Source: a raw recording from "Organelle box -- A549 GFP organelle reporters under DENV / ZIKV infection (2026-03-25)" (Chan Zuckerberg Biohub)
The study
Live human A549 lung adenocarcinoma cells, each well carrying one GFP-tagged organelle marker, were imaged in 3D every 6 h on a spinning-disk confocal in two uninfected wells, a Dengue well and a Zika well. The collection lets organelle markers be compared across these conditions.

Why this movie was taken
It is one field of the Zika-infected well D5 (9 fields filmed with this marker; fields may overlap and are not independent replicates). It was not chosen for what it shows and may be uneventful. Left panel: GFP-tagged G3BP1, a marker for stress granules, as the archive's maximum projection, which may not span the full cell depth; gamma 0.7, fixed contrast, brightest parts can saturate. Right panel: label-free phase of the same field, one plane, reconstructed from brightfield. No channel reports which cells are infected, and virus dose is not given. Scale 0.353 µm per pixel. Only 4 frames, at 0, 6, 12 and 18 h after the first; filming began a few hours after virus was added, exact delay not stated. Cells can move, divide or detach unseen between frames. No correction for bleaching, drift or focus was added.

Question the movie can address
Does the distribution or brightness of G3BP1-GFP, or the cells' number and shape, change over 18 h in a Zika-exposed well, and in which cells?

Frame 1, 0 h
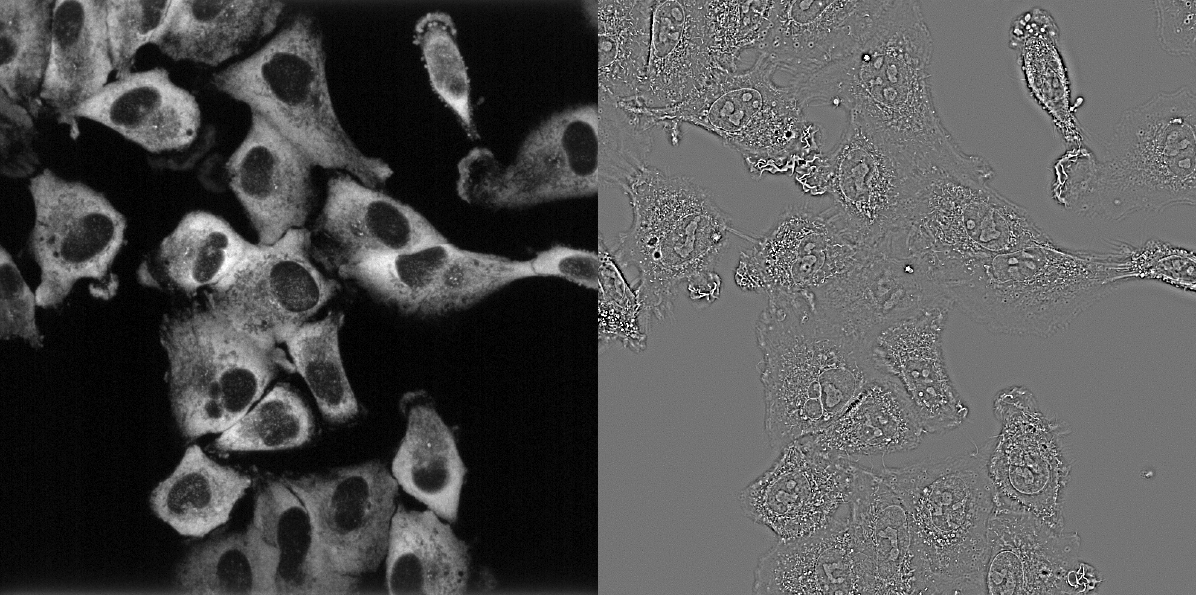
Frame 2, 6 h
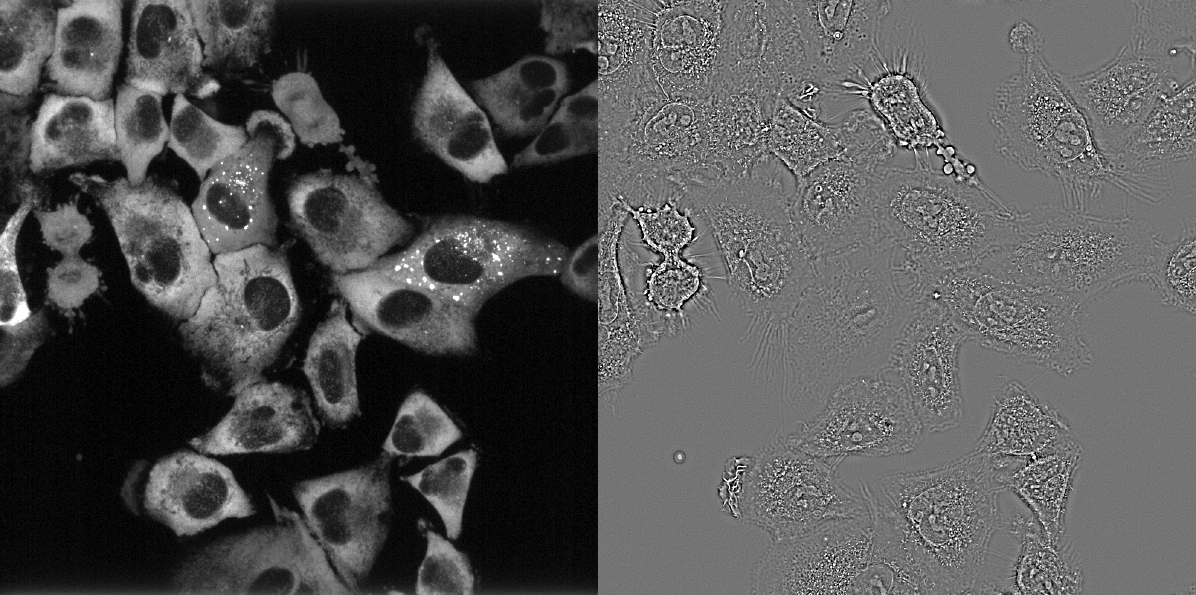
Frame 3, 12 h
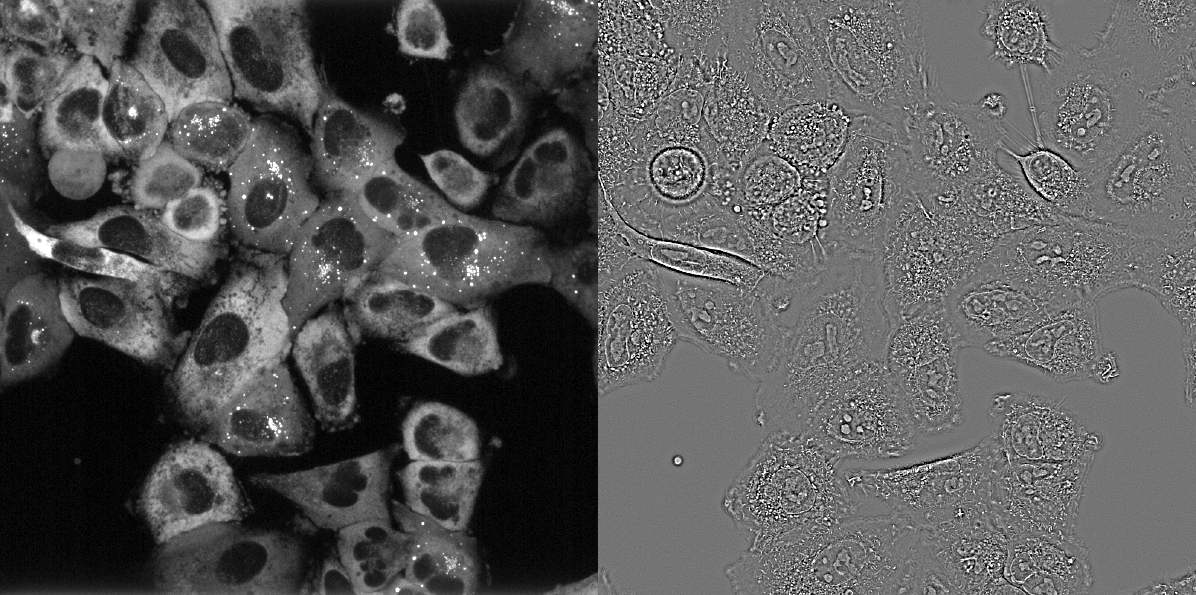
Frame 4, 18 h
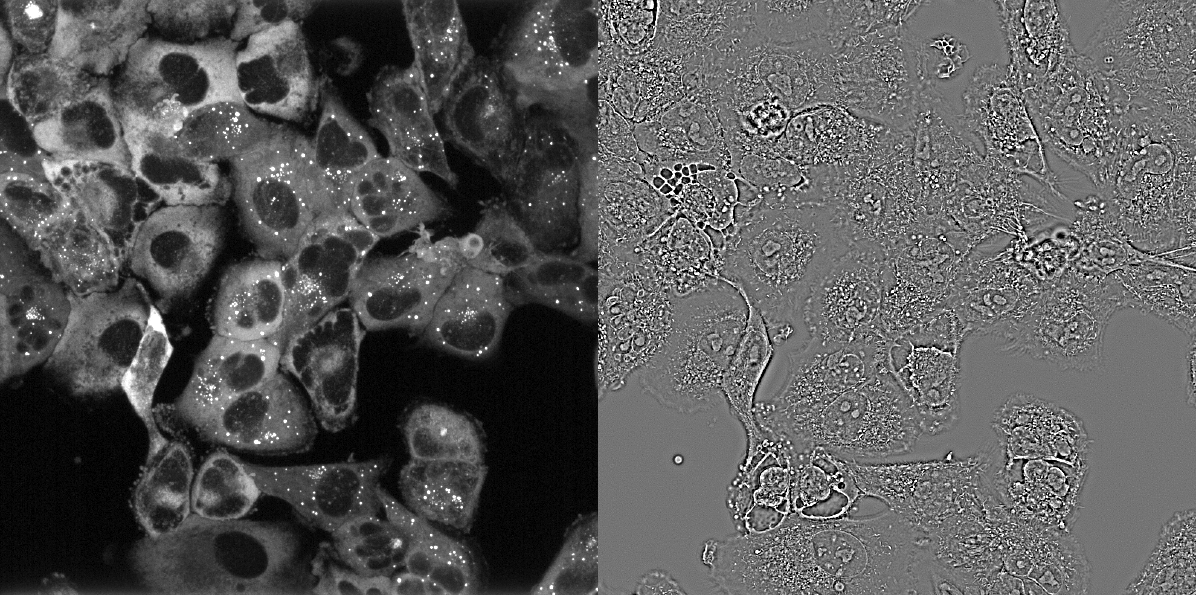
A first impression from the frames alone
G3BP1 condensation recruits cells one by one, in a mosaic with sharp boundaries between touching neighbours. Frames show two cells with dozens of G3BP1 foci at 6 h, about a dozen at 12 h and roughly 25 of about 47 at 18 h, beside diffuse neighbours. Focus size does not obviously grow, so the population response rises mainly by recruiting cells. The uninfected fields described in the notes stay diffuse. Inference: a threshold-like internal trigger, probably sensed viral RNA, crossed at different times. An antiviral response in uninfected but primed cells is not excluded.

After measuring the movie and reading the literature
Zika-exposed cells form G3BP1 dots one by one
In a Zika-exposed well, a growing share of cells (0 of 26 at the start, about 21 to 26 of 46 after 18 hours) gather the protein G3BP1 into many small dots while others stay smooth, resembling a known antiviral response of this cell line.

What cannot be tested comes first. Nothing in this movie marks infection, viral RNA, RNase L or PKR, and there is one Zika well. Why the granules form, and which kind they are, is therefore inference.

What is seen is a rising share of cells with many G3BP1 foci. By a fixed rule, 0 of 26 cells pass at 0 h, 2 of 32 at 6 h, 13 of 41 at 12 h and 21 of 46 at 18 h; by eye, 26 of 46 at 18 h. Foci per positive cell do not rise (median 19, 11, 13), so the response grows mainly by recruiting cells. Foci-rich cells lie directly against smooth ones. One cell followed by eye keeps its foci from 6 to 18 h.

Several measurements go against the stronger wording. Positive cells are not neighbours more often than chance under the fixed rule (all p at least 0.17), so the central 'patch' needs no local spread. At 18 h, 14 of 46 cells have an intermediate 3-8 strong foci, which weakens an all-or-none threshold. Stable focus size is poorly tested: foci are about three pixels wide and many peaks saturate.

The rise repeats in 2 of 2 further Zika fields from the same well, is sparse in 1 dengue field, and is absent in 2 uninfected fields at standard and strict contrast; looser contrast adds small patches and one larger one. Maximum projection can merge or stack foci, place cytoplasmic foci over the nucleus and miss part of the cell depth, so counts per cell are approximate. Gamma and saturation hide brightness growth. None of these is likely to create the rise, because uninfected wells processed identically and similarly crowded stay diffuse. Averaging over time is not involved; 6 h gaps hide how abruptly a cell changes.

The likeliest explanation is ordinary for A549 cells: viral RNA activates RNase L, and small round RNase L-dependent bodies form in cells at different times. The nearest opened work, PMC7008361, shows such bodies live in A549 after synthetic double-stranded RNA. They are reported in Zika infection, and RNase L activation varies between dengue-infected A549 cells. PKR stress granules, bystander responses and a well effect remain open.

The record reports no result. What is left as new is a live G3BP1 time course in a Zika-exposed well, not found in the searches made. Double-stranded RNA staining of the same cells, RNase L and PKR knockouts, a second Zika well and frames every few minutes would decide.

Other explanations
1. PKR/eIF2α stress granules in infected cells (~0.2). For: same marker; Zika PKR-dependent granules are described in background of PMC6613768. Against: small round form; RNase L reported to limit them in A549. Not separable here.
2. G3BP1 at viral replication or assembly sites (~0.1 for the scattered foci). For: reported for Zika; a single juxtanuclear mass or haze in some cells. Against: foci scattered to the cell edge.
3. Uninfected primed bystanders (~0.08). For: no infection marker. Against: no excess of positive neighbours, though a well-wide signal would give none either; RLBs are reported to need RNase L cleavage.
4. Well or culture effect unrelated to virus (~0.05). One Zika well; cannot be excluded.
5. Imaging artefact (<0.03). Median foreground falls from 54.9 to 44.4 in the main field, against the rise in foci; a lower background could lift relative contrast, but isolated foci are saturated, and the uninfected fields on the same schedule stay diffuse.

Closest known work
Nearest: PMC7008361 (opened in passages): live A549 after poly(I:C); 87% of cells form small RLBs, 261 min on average. Same: cell line, small granules, less than all cells. Differs: synthetic dsRNA, live marker PABPC1. Left as new: a live G3BP1 time course in a Zika-exposed well.
PMC11234502 (opened): review; RLBs small, spherical, reported in dengue, Zika and West Nile infection; no live Zika time course in the passages read.
PMC8177694 (opened in passages): per-cell RNase L heterogeneity in dengue-infected A549; fixed cells, other virus and readout.
PMC10830107 (opened in passages): wild-type A549 make RLBs, RNase L-knockout make stress granules; fixed.
PMC13336449 (opened in passages): Zika/dengue A549, viral sfRNA moves to PABPC1-positive RLBs, especially without UCHL3; live G3BP1 not seen in passages read.
PMC6613768 (opened in passages): Zika in Huh7, arsenite granules suppressed, G3BP1 relocalised to replication sites.
PMC13426940 (abstract only): adenovirus mutants give RLB-like granules or stress granules.

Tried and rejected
Low-contrast detector counted cytoplasmic texture at 0 h and in controls. First normalised run returned nothing. Watershed outlines gave foci to the wrong neighbour; their clustering p values (0.0006-0.008) were discarded, and so was the eye-label p=0.016 after the fixed rule gave none. Diffuse depletion in positive cells was inconsistent: 0.291 versus 0.208, 0.244 versus 0.226, 0.205 versus 0.257 at 6/12/18 h, in boxes that include background. Phase gave no clear infection sign by eye.

